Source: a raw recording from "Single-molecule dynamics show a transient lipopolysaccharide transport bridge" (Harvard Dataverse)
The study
The authors label one subunit at a time (LptA, B, C, D or E) of the machine that carries LPS from the inner to the outer membrane, and film single molecules by TIRF microscopy, which lights only the cell side next to the coverslip. The bacteria are inferred to be live Escherichia coli.

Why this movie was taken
It is one recording of an arabinose series (labels 0, 1, 5, 15, 30; concentrations unknown) inducing LptC(G153R), a mutant with disrupted LptA binding. This one is dose 5. Grey spots are fluorescently labelled LptC, an inner-membrane-anchored subunit; the tag and dye are unknown, and the record does not make clear whether the labelled copy is wild type or mutant. Single panel, no cell outlines, no stimulus during filming. 150 frames, 0.10 s apart, 0 to 15.2 s, from the start of a 51 s recording. The field is a spot-rich 30.7 µm crop, enlarged to 0.080 µm per pixel, smoothed, background-subtracted, with fixed contrast and no bleach or drift correction. Spots can vanish by bleaching, blinking or leaving the lit zone; some may be dye on the glass. Brightness and spot counts cannot be compared between movies.

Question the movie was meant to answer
How do single LptC molecules move when LptC(G153R) is induced at this dose?

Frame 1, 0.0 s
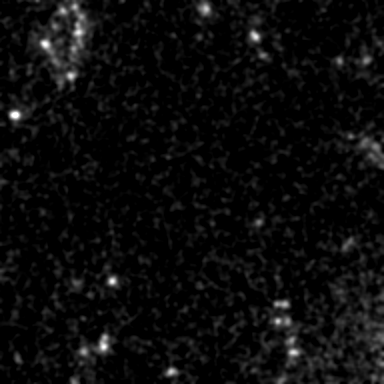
The Lpt machine is a protein bridge that carries LPS from the inner membrane, across the periplasm, to the outer membrane. From other work, LptB2FG burns ATP to extract LPS, LptC receives it and passes it to LptA, and LptA connects to LptD/E in the outer membrane. LptC has a single membrane helix, so a free copy should diffuse in the inner membrane, while one tied through LptA to the slow outer-membrane LptD/E should be nearly held in place. G153R weakens the handover to LptA. Induced mutant could therefore occupy LptB2FG without completing bridges, or displace wild-type LptC; the movie tests whether labelled molecules are confined or roam at this dose.

At the start, LptC is visible as sparse puncta, probably one or a few molecules each. Several line up over roughly 4 µm in the lower right, as expected for copies spread along a rod-shaped cell, and a denser group traces an elongated outline at upper left, consistent with envelope labelling, though it looks wide for one E. coli cell. Compact spots suggest little movement within the exposure, while hazier signal could be mobile, out-of-focus or crowded LptC. Isolated spots, such as the one in the close-up, may be dye on glass. One frame cannot separate bridged from free LptC.

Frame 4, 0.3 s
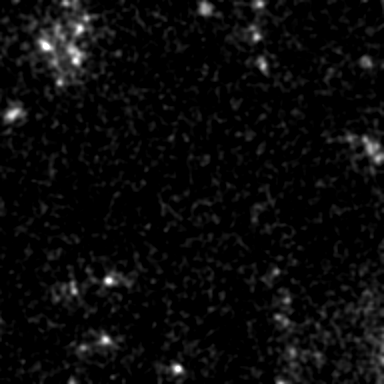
LptC shows two behaviours within these 0.3 s: some copies stay put while others move along the cell. A bright spot on the flank of the large upper-left group, the spot at the top edge and the middle spot of the upper chain remain within a few tenths of a micrometre, as expected if held in an assembled bridge, though 0.3 s is too short to prove it.

In the same upper chain, the lower spot shifts progressively by about 0.8 µm along the chain's axis. If it is one molecule, that is membrane-like diffusion, probably LptC alone or in LptB2FGC without a bridge. In the lower-right line, spots dim and others appear along the same axis; movement, blinking or leaving the lit zone could each explain this, and identities are uncertain.

The close-up spot is less isolated than I suggested. A second signal appears about 2.7 µm away along a shallow line, and the bright spot itself shifts about 0.3 µm while staying as compact as a single dye. Slowly moving LptC in a rod-shaped cell fits that better than dye fixed to glass. The mutant's contribution cannot be assigned from this movie alone.

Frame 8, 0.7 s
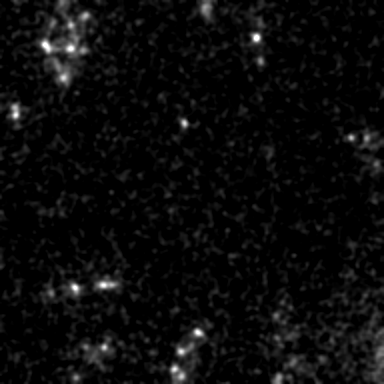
LptC continues to show held and changing signals side by side. Two neighbouring spots at the right edge keep nearly the same positions throughout this interval, and the flank spot of the upper-left group stays in place while the signal inside that group rearranges from frame to frame. A freely diffusing single-helix protein would typically wander a few tenths of a micrometre in this time, so the steady copies are probably restrained, perhaps by LptA bridges, though 0.4 s cannot prove it. The lower spot of the upper chain jumps back and forth by up to about 0.5 µm along the chain while the middle spot stays still, which fits a mobile copy, or two overlapping ones, beside a held one.

The close-up row spans about 4 µm, plausibly one rod-shaped cell. Its brightest signal stretches along that axis, suggesting mobile or overlapping LptC. The spot below it dims at 0.6 s and partly recovers at 0.7 s, as a blinking dye would.

At 0.7 s several spots appear along an oblique line near the bottom. One copy at the lower end of that line has been lit in nearly the same place from the start, so the cell did not swing into the lit zone as a whole. Copies lighting up or arriving along a cell already resting there fit better, although the near-simultaneous appearance is unexplained and tilting of one end remains possible.

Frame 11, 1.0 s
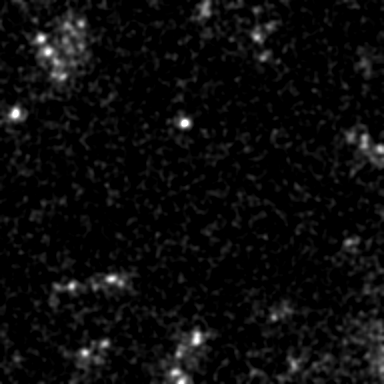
LptC mostly holds position over these 0.3 s, while intensity changes faster than its membrane diffusion could explain. The isolated midfield spot barely moves and stays bright from 0.8 s; it lies more than 5 µm from any labelled cell, so dye on glass is likelier than a bridged copy. In the lower-left row, emphasis switches between two sites about 1.3 µm apart from 0.9 to 1.0 s. One molecule covering that distance in 0.1 s would need a diffusion coefficient of several µm²/s, far above what the other copies here show, so different copies blinking or overlapping is likelier. That row spans about 5.5 µm, not 4, suggesting a long cell or two end to end.

The flank signal of the upper-left group resolves into two sites about 1 µm apart from 0.8 s, so my single held copy was too simple. The middle upper-chain spot loses over a third of its brightness within one frame after 0.8 s but stays lit at the same position, so blinking, or the loss of one of several overlapping dyes, fits better than complete bleaching. The oblique bottom line persists, its upper copy dimming briefly before sliding inward.

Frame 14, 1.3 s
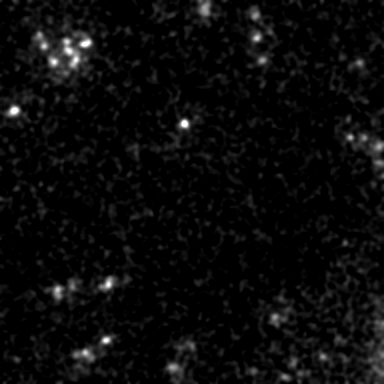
LptC shows different degrees of restraint in this interval. The midfield spot stays bright and moves less than about 0.1 µm, so stage drift is negligible, and dye on glass would do the same. The bright copy at the left edge shifts about 0.25 µm after 1.1 s, so it is less likely to be stuck dye. Such slow wandering could be LptC within a larger inner-membrane complex, or small movements of the cell. The lower upper-chain spot shifts about 0.3 µm in one frame, then barely moves, which could be a mobile molecule pausing or a change between overlapping molecules.

In the upper-left group, signal moves from the flank into the interior as separate puncta sharpen there. Both flank spots dim and shift, weakening my reading of two held copies; crowding prevents tracing identities.

The upper copy of the oblique bottom line slides about 0.6 µm down that line between 1.0 and 1.3 s, dimming as it goes, while the lower copy stays lit near its place. The upper part therefore fades largely because its LptC moves along the cell, and the whole cell need not tilt out of the lit zone.

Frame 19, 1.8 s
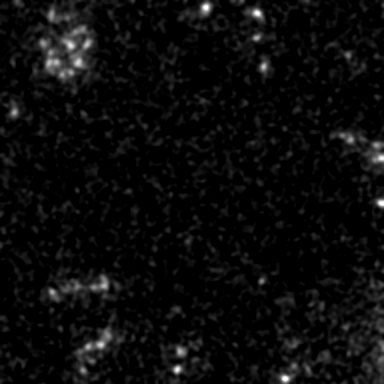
The isolated midfield dye is lost outright here, while LptC in crowded cells keeps redistributing. The midfield spot, steady since 0.8 s, vanishes between 1.3 and 1.4 s with no preceding drift and does not return by 1.8 s. Abrupt loss fits one fluorophore bleaching or entering a long dark state, so it was probably a single molecule. It stood several micrometres from any labelled cell, so it was probably stuck to the glass and says little about LptC. Likewise, a compact signal appears at the right edge at 1.6 s and stays put, clear of the nearest labelled cell, as dye landing or recovering on glass would. The middle upper-chain spot, by contrast, lies on a cell's axis and also keeps its place, so it remains a candidate for anchored LptC.

In the upper-left group, separate puncta give way to a broken outline by 1.5–1.6 s, then signal refills the interior. Mobile, overlapping LptC could do this, but at about 4 µm wide the group is more likely several cells or a clump. In the lower-left row, signal spreads into a nearly continuous 4–5 µm streak by 1.7–1.8 s, suggesting LptC mobile along a rod-shaped envelope. The left-edge copy dims and blurs rather than switching off, so moving out of the lit zone is plausible.

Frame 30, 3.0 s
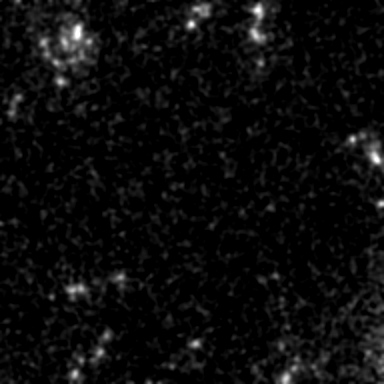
LptC in the lower-left row keeps redistributing along one fixed straight axis, as expected for copies moving in the inner membrane of a narrow rod. Signal gathers in the right half by 2.0–2.2 s, spreads into a streak by 2.8 s, then separates into two patches about 3.5 µm apart. Blinking among several copies could contribute, so this is not one molecule's path. The spot at the row's left end moves only about 0.2–0.3 µm until 2.7 s and is faint by 3.0 s; the end of the cell may limit it as much as any partner does.

The top copy of the upper chain shifts only about 0.2 µm from 2.4 to 3.0 s, while the middle spot below it stays fixed to within about 0.1 µm and is the better candidate for a bridged complex. The right-edge signal dims and recovers at one site, favouring a fixed, blinking dye on glass.

The upper-left puncta repeatedly fall on straight lines that converge toward the group's lower tip, most clearly along its left flank at 2.1 s. Several rod-shaped cells splayed from a common end therefore fit the group, with their LptC together giving an outline about 4 µm across.

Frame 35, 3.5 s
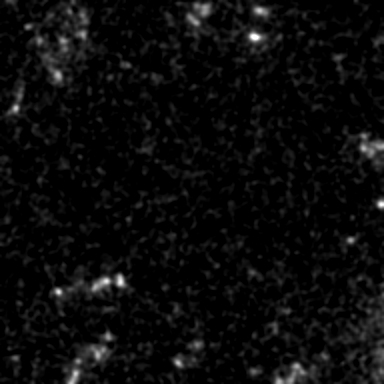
LptC in the left-edge cell spreads along one narrow axis, as expected for inner-membrane copies confined to a thin rod. Its signal stretches to about 1.5–2 µm by 3.2–3.3 s, resolving into three beads, then concentrates at the middle position at 3.4 s and trails as a streak at 3.5 s. Several mobile or blinking copies fit this better than my single left-edge copy, if this is the same cell.

The copy at the lower tip of the upper-left group creeps about 0.5 µm inward over 0.5 s. As a single molecule's path, this implies roughly 0.1 µm²/s, slow enough for LptC in an inner-membrane complex. The right-edge signal stays fixed, arguing against stage drift; local cell movement remains possible.

The lower-left row regains signal near its left end while its right-end signal holds from 3.2 s, so held and redistributing copies probably coexist there. The isolated midfield signal at 3.1 s lasts one frame, possibly a brief dye landing.

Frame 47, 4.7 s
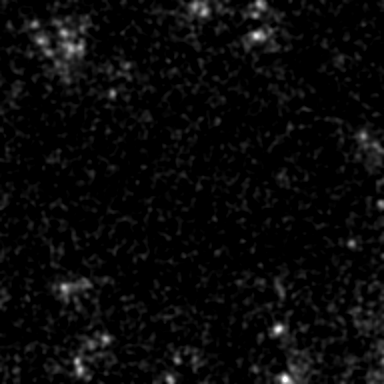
LptC stays mobile along most envelopes while a few copies remain held, and the longer window separates these better. The middle spot of the upper chain has been lit in every frame since the start and keeps within about 0.1–0.2 µm. At 0.1 µm²/s, a plausible rate for an unbridged inner-membrane complex, a molecule would typically wander more than 1 µm in 4.7 s, so whatever is there is fixed. A bridge to LptD/E would do this, but it is held as firmly as the right-edge dye on glass, so stuck dye beneath the cell, or successive copies sharing one site, cannot be excluded.

In the lower-left row, LptC signal spans the cell at 3.5–3.7 s, gathers in the right half at 4.1 s, spreads again, then remains mainly at the left by 4.7 s. The right-end signal I called held has moved and gone, so that reading was too strong. Diffusion along the rod with some bleaching fits.

A pair of signals in the lower right resolves into one bright copy that barely shifts from 4.5 to 4.7 s. Near the right edge, a faint spot seen at 3.5 s returns within about 0.3 µm by 4.7 s, suggesting blinking at one site.

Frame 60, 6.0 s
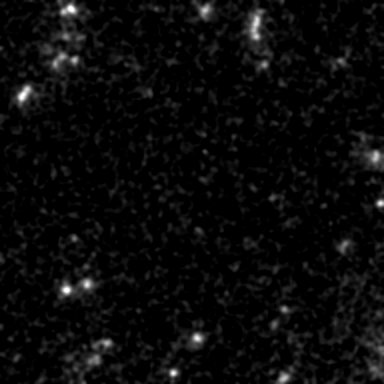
LptC shows both restraint and spread within single cells. In the left-edge cell, faint signals along one oblique axis brighten into a compact spot that holds within about 0.3 µm from 5.3 to 5.8 s, then stretches along that axis by 6.0 s. Several copies converging and separating, or one held copy joined by a mobile neighbour, would fit; actual binding and release cannot be shown.

The middle upper-chain spot keeps its place throughout, strengthening the case that it is fixed. The roughly 2 µm lengthwise streak at 5.9–6.0 s comes from other LptC copies lighting up or arriving about 1.2–1.5 µm above it, beside the fixed spot and not at its expense.

In the lower-left row, the left-hand site is bright soon after 4.7 s, weak while LptC brightens to its right at 5.3 s, and bright again within 0.2 µm by 6.0 s. A held, blinking copy beside mobile ones is plausible, softening my purely diffusive reading. The bright lower-right copy dims after 5.5 s but can still be traced to 6.0 s, wandering only a few tenths of a micrometre, as a slow LptC complex with a flickering dye would.

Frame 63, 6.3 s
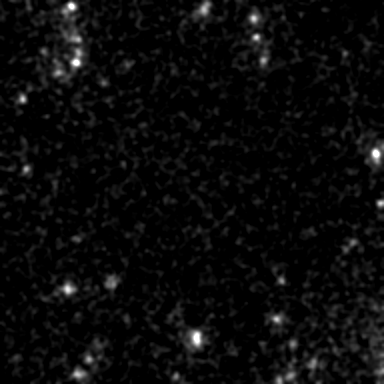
LptC looks largely restrained on this 0.3 s scale in three cells. The upper-chain streak resolves into three copies, with gaps of about 1.4 and 2 µm along the rod. The middle one does not move measurably, while the two outer ones shift up to about 0.3 µm from 6.2 to 6.3 s.

In the left-edge cell, the upper end of the stretched signal separates and disappears while the lower end stays within about 0.2 µm, favouring one slow copy whose neighbour moved away or went dark. A new spot almost 6 µm away is too distant to be that neighbour arriving by membrane diffusion, and it lies clear of any labelled cell, so it is probably dye on glass.

The left copy of the lower-left row also holds, while its partner dims and signal appears about 2 µm farther right; blinking among copies explains that better than one fast molecule. The bright copy at lower centre stays put but brightens and elongates, perhaps as another LptC overlaps it. Bridging is plausible for the held copies, but 0.3 s cannot establish it, and slowly diffusing complexes would also look still over so short a time.

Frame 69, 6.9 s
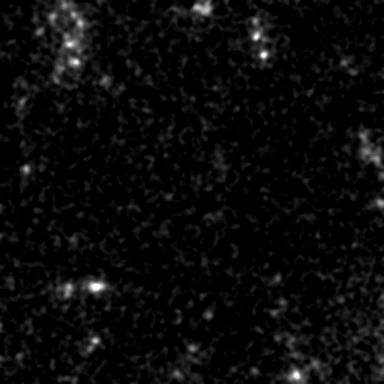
LptC in the lower-left row shows held and mobile copies side by side. The left copy stays within about 0.2 µm for 0.6 s. A middle copy is distinct at 6.5–6.6 s, while the right-hand copy moves inward by about 1.1 µm from 6.6 to 6.9 s and their signals merge into one brighter, elongated spot. If the path is one molecule's, this fast excursion suits unbridged LptC in the inner membrane; the extra brightness probably reflects overlap, which does not show binding. The earlier right-hand signal need not have been only blinking.

The lower-centre copy creeps about 0.8 µm in one general direction while flickering and dimming, so my "stays put" was too strong. A fixed spot near the left edge rules out appreciable stage drift. By contrast, the upper-chain copies shift only about 0.2–0.4 µm, still consistent with restraint.

At the right edge, one compact signal breaks into a dimmer patch about 2 µm long, as mobile copies or a bleached bright copy among others would produce.

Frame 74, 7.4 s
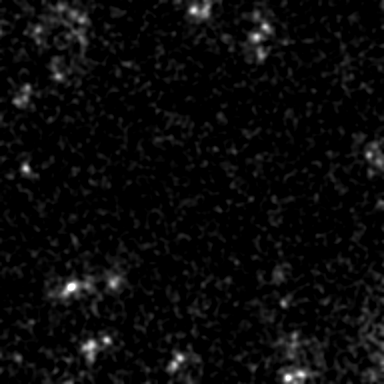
LptC copies in the lower-left row cross paths and part again, so the earlier merged signal was a brief overlap rather than a lasting association. The elongated spot splits by 7.1 s. One copy then settles within about 0.15 µm, while the fainter one moves outward along the rod until they are nearly 2 µm apart at 7.3 s, probably as unbridged LptC diffusing in the inner membrane. The inner copy almost vanishes within one frame at 7.4 s, as bleaching or blinking would produce. The left copy creeps about 0.4 µm inward from 7.1 s, so I called it held too firmly; slow diffusion in a larger complex would fit.

The middle upper-chain copy stays within about 0.1 µm throughout, and LptC at the lower tip of the upper-left group stays similarly confined from 7.0 s. Both are candidates for bridges, although binding is not visible. The bright lower-right signal resolves into two neighbouring sites about 1 µm apart, so it probably contained more than one copy.

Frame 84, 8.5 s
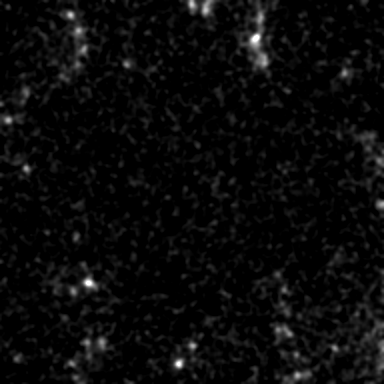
LptC in the lower-left row changes which copy dominates, without needing a fast jump. The left copy dims sharply after 7.9 s, but weak signal remains at its site. A copy about 1.2 µm to its right brightens by 8.0 s and stays within roughly 0.3 µm until 8.5 s. A spot already occupied that site at 7.7 s, so a blinking or newly lit copy that then stays restrained fits better than one molecule crossing between them. The outer copy I called diffusing lingers within about 0.2 µm before vanishing after 7.9 s, so it may alternate between moving and pausing.

The middle upper-chain site remains within about 0.2 µm, as it has since the start, and stays a candidate for a bridged complex. At lower centre, a bright copy condenses by 8.0 s and holds within about 0.1 µm from 8.2 to 8.5 s. It lies about 1.2 µm from where the earlier creeping signal was, and a dimmer spot is visible near that earlier place at 7.5, 8.2 and 8.5 s, so these are two LptC copies and not one that stopped. The unmoved spot near the left edge again excludes appreciable drift, though it is probably dye on glass.

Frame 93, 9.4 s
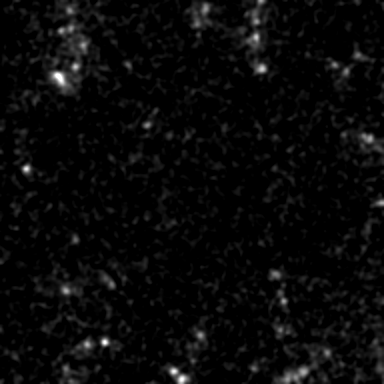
LptC in the left-edge cell brightens near one end at 9.0–9.1 s, then appears as two signals about 1 µm apart at 9.2 s; both are gone by 9.4 s. Loss of all signal there could be movement out of the lit zone or dark dyes. The fixed spot near that edge dims and recovers at the same position, so it blinks, and drift remains negligible.

In the lower-left row, the copy I called restrained fades sharply at 8.6 s. The left copy is visible again by 8.9 s and creeps about 0.6 µm outward by 9.4 s, as slow LptC diffusing in the inner membrane would, so it is not held at one site. The middle upper-chain site has been occupied since the first frame and remains the best candidate for a bridge, though it dims at 9.4 s.

At lower centre, the held copy and a second one about 1.5 µm away are both lit at 8.6–8.8 s. The held copy then fades, while the second advances about 1 µm by 9.4 s, plausibly as unbridged LptC. LptC at the lower tip of the upper-left group flashes at 8.8 s, fades, then rebuilds into an elongated signal nearby, probably several overlapping copies.

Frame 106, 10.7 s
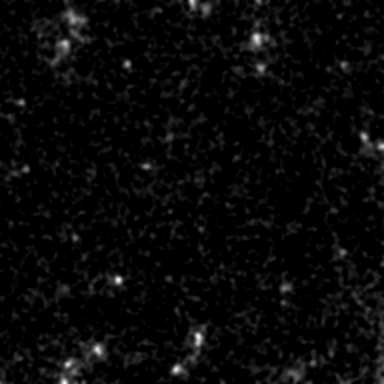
LptC at the middle upper-chain site has now held within about 0.2 µm for more than 10 s, so its dimming at 9.4 s was only a flicker. At 0.1 µm²/s a copy would typically wander about 2 µm in that time. It is fixed, perhaps by a bridge, unless it is stuck dye or a site that successive copies share. The spot about 2.4 µm below flickers but stays within about 0.3 µm through 10.7 s. It crept roughly 0.5 µm toward the end of the rod just before settling there, so slow LptC lingering near the cell's end fits it as well as anchoring.

A copy in the left-edge cell, bright at 9.8 s, creeps at first, then shifts about 0.4 µm from 10.5 to 10.7 s. The fixed left-edge spot excludes drift, so slow LptC diffusion or local cell movement fits. The upper-left group's bright tip signal dims sharply by 9.6 s and breaks into changing puncta, arguing against one stable bridge there.

In the lower-left row, the left copy is lost between 10.0 and 10.3 s. Nearer the other end, a copy already lit at 9.5 s wanders a few tenths of a micrometre, approaches a second signal farther out, and by 10.5 s only one compact spot is seen there, holding to 10.7 s. Overlap or loss of one copy would both give this.

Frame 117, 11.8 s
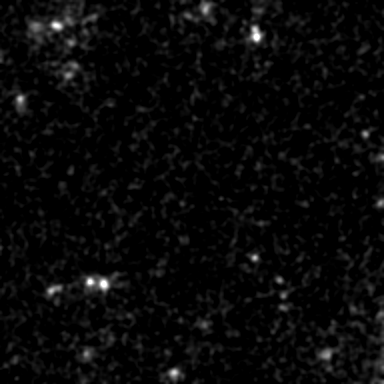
LptC in the lower-left row spreads, then resolves into two slow copies. The compact spot I thought was settling lasts less than 0.2 s more: signal smears along the rod by 10.9 s and breaks into faint patches at 11.1 s, so my reading of a settled copy was premature. Two bright spots follow about 0.9 µm apart at 11.3 s, draw together to about 0.5 µm at 11.4–11.5 s, then separate again to about 1.1 µm by 11.8 s. Each moves only a few tenths of a micrometre, as expected near 0.1 µm²/s, plausibly LptC in an unbridged inner-membrane complex. Such a close approach followed by parting gives no sign of lasting association.

The lower-centre LptC holds within about 0.3 µm from 10.9 to 11.4 s, then its signal shifts about 1 µm along the cell by 11.8 s and dims. That could be intermittent restraint, or a second copy taking over.

The middle upper-chain site persists, weakening at 11.2 s and recovering, but around 11.8 s it looks like two overlapping spots, so it no longer represents one copy alone. Its lower neighbour is lost, so that anchoring is unconfirmed.

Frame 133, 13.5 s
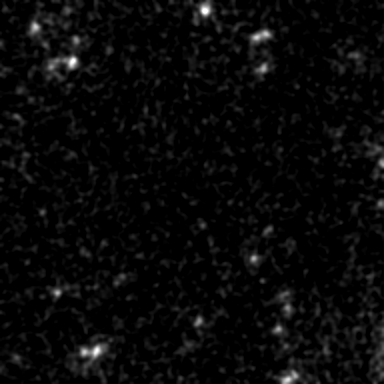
LptC at the middle upper-chain site stays within about 0.2 µm for another 1.7 s, now beside a second copy about 0.75 µm across the rod, so neighbouring copies can look restrained within one cell width. The site 2.4 µm below lights again by 12.5 s and holds roughly to 13.5 s; a blinking dye on an anchored copy would return there, though so would slow LptC near the end of the rod. Bridges to LptD/E are plausible, though successive copies could share each site.

In the lower-left row, the two slow copies become one especially bright spot by 12.3 s, probably by overlap. It creeps about 0.3 µm until 13.0 s. A dimmer spot is already lit about 0.8 µm farther right at 12.9 s and remains after the bright one fades at 13.1–13.2 s. The two were briefly visible together, so loss of one copy beside another explains the change better than one molecule's excursion. The left signal shifts about 1.3 µm between 12.6 and 13.0 s, as unbridged LptC could, unless another copy lit up. A right-edge spot stays fixed, excluding drift.

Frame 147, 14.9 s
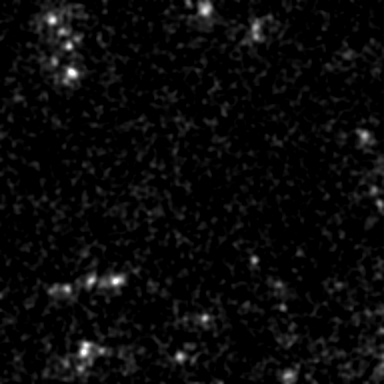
LptC in the lower-left row goes nearly dark by 14.0 s, then returns in stages from 14.1 s, first near the right end and middle and then at the left, as three copies about 2 µm apart by 14.7 s. Regular spacing need not mean ordered assembly. The left copy stays within about 0.2 µm from 14.7 to 14.9 s, while the right one creeps about 0.5 µm inward over 0.5 s, as slow diffusion in an inner-membrane complex would. Separate dyes recovering one after another fits this staged return; cell movement relative to the lit zone would tend to bring them back together.

The middle upper-chain site has now been occupied for nearly 15 s, and its lower neighbour reappears within about 0.2 µm at 14.7 s, consistent with anchoring. By contrast, the lower-centre copy shifts about 0.8 µm by 14.0 s, pauses, goes dark, then reappears nearby, probably as one blinking, intermittently mobile LptC.

The upper-left puncta now spread about 2 µm across, still wider than one rod, as expected if several adjacent rods lie there and some of their LptC has gone dark. At this dose LptC looks mixed, restrained and mobile; the mutant's share remains unresolved.

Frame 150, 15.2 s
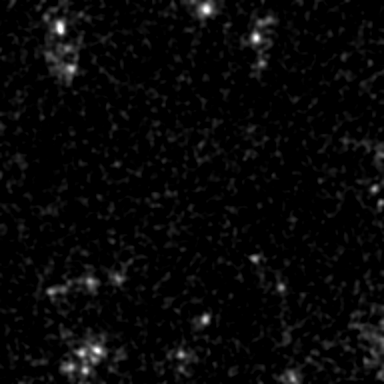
LptC in the lower-left row mostly changes in brightness here, not position. The middle copy stays within about 0.15 µm. The right-hand signal drops sharply between 15.0 and 15.1 s but leaves a weaker spot within about 0.3 µm, as loss of one dye beside another emitter, or partial blinking, would. That signal shifts outward and back by up to 0.5 µm, so its inward creep was not sustained. My single left copy is really two sites about 1 µm apart, and the outer one dominates by 15.2 s.

The middle upper-chain site brightens in place, remaining the best candidate for anchoring, though it is no less still than dye fixed to the glass. In contrast, LptC in the lowest left group changes from two overlapping spots to four puncta across about 2.5 µm, so mobile or blinking copies, perhaps in more than one cell, are likely.

This excerpt therefore ends with restrained and mobile LptC together. It establishes neither bridge occupancy nor G153R's effect, which require tracking and comparison across doses.

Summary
The Lpt machine carries LPS across the envelope. From other work, LptB2FG extracts LPS using ATP, and LptC passes it to LptA, which bridges to LptD/E in the outer membrane. Bridged LptC should be nearly held, as another inner-membrane protein, TolA, is when linked to outer-membrane proteins [PMC5852019]; unbridged LptC should diffuse. In this movie, labelled LptC mostly creeps along its cell, and a few sites stay fixed. The middle upper-chain site is lit in every frame from 0.0 to 15.2 s and usually strays less than 0.1 µm. Bridge anchoring is a plausible reason. In the lower-left row, signal spread along the rod (1.8 s), merged and separated (6.6–7.3 s), and broke into several sites (15.2 s), as mobile copies mixed with blinking ones would. The midfield spot vanished in one step at 1.3–1.4 s, probably by bleaching; like the fixed spots near the left and right edges, it lay clear of any labelled cell and was probably dye on glass. Those fixed spots show that stage drift is negligible.

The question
The movie answers this partly. At dose 5, most LptC on cells that can be followed for about a second moves slowly, with a median near 0.06 µm²/s and no sharp division between held and free copies; faster copies would be missed. About one track in seven is effectively still. Mobility is best seen in the lower-left row at 6.6–7.3 s and at lower centre, where a copy advances about 1 µm from 8.5 to 9.4 s. Measured the same way, still tracks made up about a quarter to a third in two no-arabinose movies, 12–17% in this and two other dose-5 movies, and about 10% in one dose-15 movie. That is the direction expected if G153R reduces bridging, but it rests on few fields, and the labelled copy's genotype is unclear. I cannot show bridging itself: glass-bound dye also looks still, and the cell-wall mesh has been proposed to confine another inner-membrane protein, TonB [PMC5147803].

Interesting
First, the middle upper-chain and top-edge sites stay lit for essentially the whole movie. They could be long-lived bridges, places that successive copies reuse, or dye stuck beneath a cell. The middle site is exactly as still as off-cell dye, so I am confident of the fixity but not the cause. Two-colour imaging with LptD and LptA depletion would test it.

Second, a held LptC (8.2–8.5 s) and a moving one (8.5–9.4 s) at lower centre are both visible at 8.6–8.8 s, so they are two copies, not one switching state. Later pauses and moves there (10.9–11.8 s, by 14.0 s) could still be reversible capture. My confidence is low, since copies may swap. Sparser labelling with brighter dyes and state-switching track analysis would help.

Third, the upper-left group draws an outline 3–4 µm wide at 0.0 and 1.8 s. Its LptC falls along several straight lines converging on one tip, so it is a splayed cluster of ordinary rods, not one misshapen cell. I am fairly confident; phase contrast or a membrane dye would confirm it.

